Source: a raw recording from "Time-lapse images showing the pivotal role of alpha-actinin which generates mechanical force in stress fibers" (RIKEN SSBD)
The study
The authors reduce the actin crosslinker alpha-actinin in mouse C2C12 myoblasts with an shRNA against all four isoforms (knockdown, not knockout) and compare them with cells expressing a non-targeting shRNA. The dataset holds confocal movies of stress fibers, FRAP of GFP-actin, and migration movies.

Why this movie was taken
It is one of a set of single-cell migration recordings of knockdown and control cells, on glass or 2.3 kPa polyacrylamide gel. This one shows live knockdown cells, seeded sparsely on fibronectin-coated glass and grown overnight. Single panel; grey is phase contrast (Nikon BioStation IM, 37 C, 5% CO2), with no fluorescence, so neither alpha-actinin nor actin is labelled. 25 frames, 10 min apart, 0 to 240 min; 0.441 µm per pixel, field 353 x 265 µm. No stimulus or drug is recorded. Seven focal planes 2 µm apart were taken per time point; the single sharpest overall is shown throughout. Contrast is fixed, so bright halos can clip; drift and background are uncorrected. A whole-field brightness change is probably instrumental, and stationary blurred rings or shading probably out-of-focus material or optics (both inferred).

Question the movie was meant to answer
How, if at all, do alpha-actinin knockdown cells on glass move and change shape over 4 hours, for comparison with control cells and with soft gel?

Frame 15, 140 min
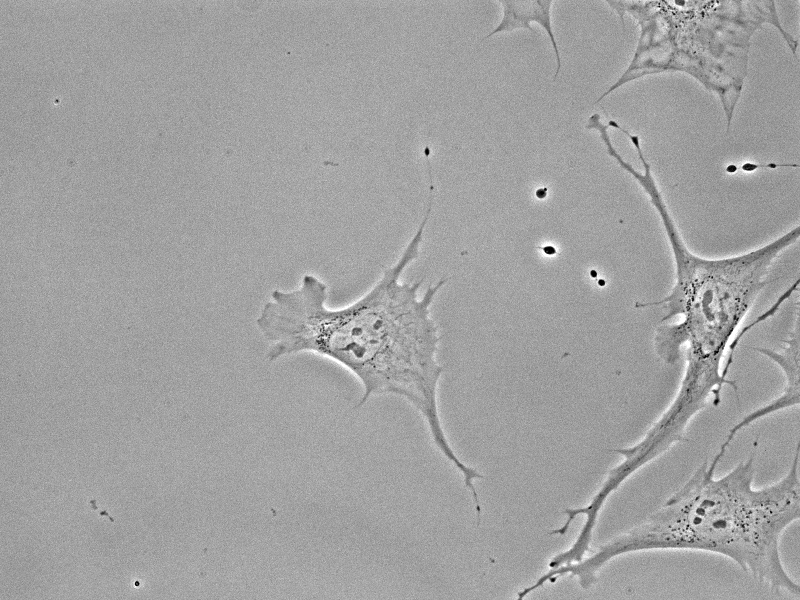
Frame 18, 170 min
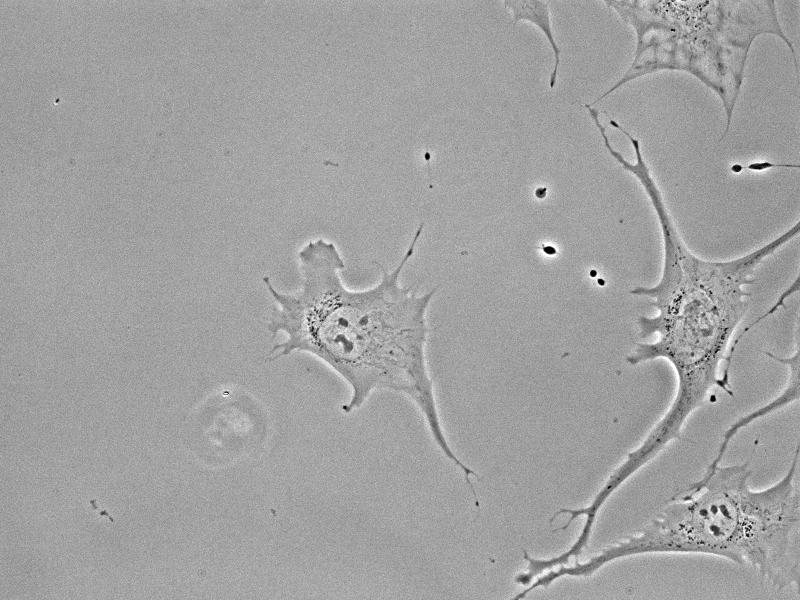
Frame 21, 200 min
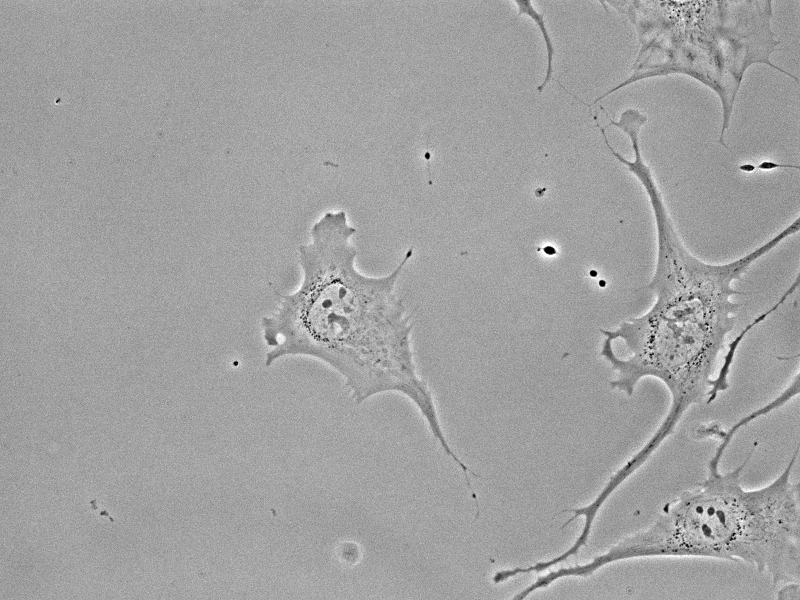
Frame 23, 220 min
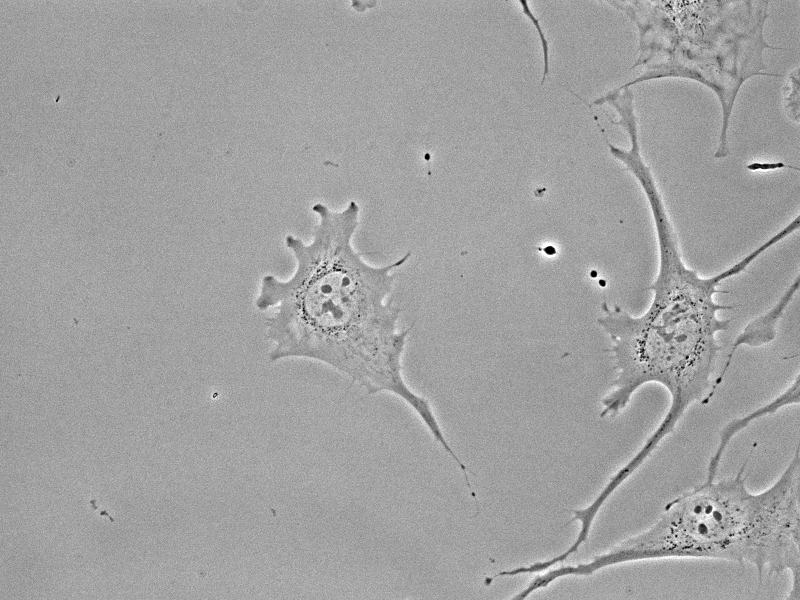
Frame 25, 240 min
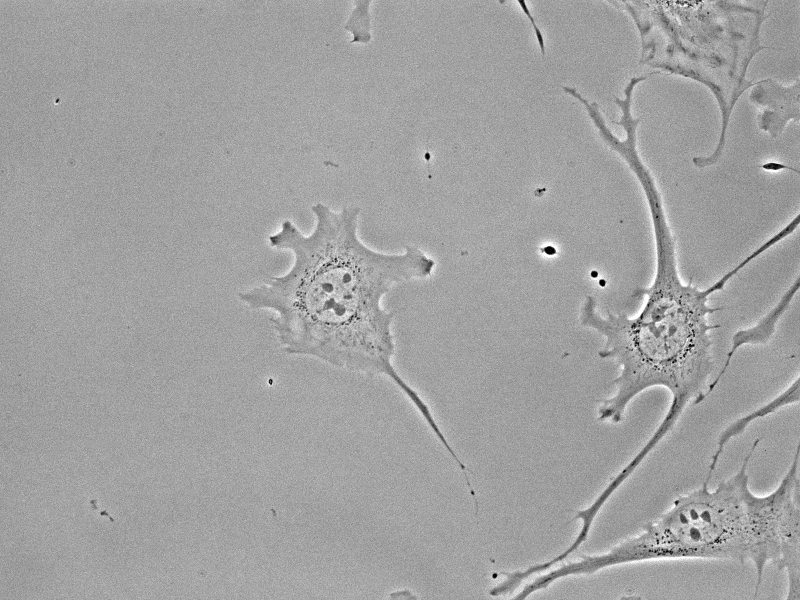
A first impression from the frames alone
Swellings run repeatedly down a thin process and flare at its tip, like the growth-cone-like waves of neurites. Seen: the strand is thin with a separate-looking end bead at 160-170 min. A thick swelling lies upstream at 180, approaches by 190 and flares at the tip by 200. The strand is thin and beaded again at 210, a second swelling is upstream at 220 and at the tip by 230, and at 240 the tip is thin while another swelling sits upstream. That is two full passes and perhaps the start of a third, roughly 30-40 min apart. Known: neurites carry recurrent actin-rich, growth-cone-like waves that deliver actin and membrane to the tip. Inference: a myoblast process may use a similar pulsed supply, in which each wave rescues a strand that is draining into beads. This goes beyond the notes' refilling because the swellings recur and travel in one direction. Control tails also refill, so knockdown is not needed.

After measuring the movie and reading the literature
Swellings repeatedly travel down a thin myoblast process
In a movie of mouse muscle precursor cells, flat swellings twice slid along one thin process to its tip and a third was on its way, at about 2 µm per minute, and similar travelling swellings were followed in one other knockdown movie and one control movie.

Mechanism first: no actin is labelled, frames are 10 min apart and no inhibitor was used, so what drives these swellings is untested. What is seen is movement.

On one thin process beside the elongated neighbour, two swellings run to the tip and a third is half-way when the movie ends. The far end of each swelling lies 18, 39 and 59 µm from the image edge at 180, 190 and 200 min, 14, 36 and 59 µm at 210, 220 and 230, and 15 and 37 µm at 230 and 240. Speed is about 2 µm/min and re-entry 20-30 min, slightly shorter than the reader's estimate. A frame-shuffle test favours distal travel (p=0.002), but a looser width threshold tried earlier did not (p=0.71), so the test depends on segmentation. No pass is seen from 130 to 160 min.

The frames are single focal planes, not projections or averages, with no drift. Ten-minute sampling is the one feature that could create false motion. Longer passes elsewhere argue against that: two on one process of knockdown _9, over 61 and 73 µm, and one of 75 µm to the tip of a control tail, plus one control pass not followed to the tip. That is 7 tracked passes on 3 processes, in 2 of the 5 other movies. They were picked by eye. Automated tests on these other processes showed no direction, and some lobes broaden or lie backward. One control process is enough to say knockdown is not required, not that rates are equal.

The best explanation is a growth-cone-like actin wave. Hippocampal waves move at 2-3 µm/min, two to three per hour, flare the membrane and draw the tip back before arrival (PMC5741660); they widen the shaft (PMC4805541). The match is partial: 4 of 7 passes fall in that speed range, intervals are about 40 and 50 min on the other two processes, and the main tip retracted (7 µm) before 1 of 2 arrivals. A squeezed bolus of cytoplasm is the main rival; the flat ragged outline argues against it.

The proposed rescue is not supported. Beads return within 10 min and the tip gains only about 6 µm in 70 min. In neurons too, waves are reported not to boost outgrowth.

The nearest opened paper by cell type describes ruffles like cyclic actin waves in lines including C2C12 on suspended fibres, at 6.6 µm/min (PMC7374753). What is left as new is the slower, recurrent, tip-directed form on flat glass. The likely source paper could not be opened; its group's review, read in passages, concerns stress fibre mechanics and migration.

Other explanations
1. Bolus of cytoplasm squeezed along the strand (pearling or peristalsis): about 0.15. For: swellings become dark and thick near the tip (200, 230 min); beads are present; in NT_1 dark beads stay put or shift back. Against: flat ragged lamellae upstream. Not separable without markers.
2. Local lamellipodia appearing in turn, read as movement because of 10 min sampling: about 0.12. For: 2-3 points per pass in the main movie; KD_9 lamella at 30-40 min broadens backward; NT_1 side lobe at 0-20 min lies nearer the cell body with time. Against: same order repeated, four-frame tracks elsewhere.
3. Focus, drift, overlying cell: about 0.02. Single plane throughout, no drift, strand sharp on clear background.
4. Required effect of knockdown: about 0.01; a control shows it (1 control process tracked). Any difference in rate or speed is untested.

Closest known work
PMC7374753 (opened in passages), nearest by cell type: cell lines including C2C12 on suspended nanofibres form membrane ruffles resembling cyclic actin waves, advancing at 6.58 µm/min. Different: 3D fibres, ruffles spiral about the fibre, about 3 times faster. It cites Guetta-Terrier 2015, Protrusive waves guide 3D cell migration along nanofibers, which I could not open.
PMC5741660 (opened in passages), nearest by behaviour: neuronal actin waves, 2-3 µm/min, 2-3 per hour, flaring, tip retracts before arrival, no boost to outgrowth. Different: neurons, labelled actin.
PMC4805541 (opened in passages): neuronal waves widen the shaft and raise local volume.
PMC5372798 (opened, one passage): interval between waves scales with neurite width; neurons.
PMC3206032 (abstract only): ventral adhesive F-actin waves in several cell lines. PMC13538037, PMC12457675 (abstracts only): neurons.
Left as new: slower, tip-directed, recurrent swellings on thin C2C12 processes on flat glass.

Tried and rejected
- Fixed-axis kymographs, KD_9 and NT_1: no direction (p=0.55, 0.25). The mask misses pale lamellae and processes leave the axis, so this is a failed measurement, but it gives no support either.
- Looser-threshold widths: main strand not directional (p=0.71); NT_1 correlated both ways (0.29 forward at 7 µm, 0.25 back; difference p=0.33), mostly static structure. Direction in the other movies therefore rests on hand-marked sequences, picked because they looked like passes and not scored blind; backward passes were not counted.
- Main strand before 130 min: lamella meets the neighbour at about 80-110 min, strand mostly off-field, not scored. Between 130 and 160 min no pass is seen.
- Neighbour's upper process: one lamella at 80-100 min, no recurrent series.
- Rescue or elongation: about 6 µm net in 70 min with beads returning; not supported.

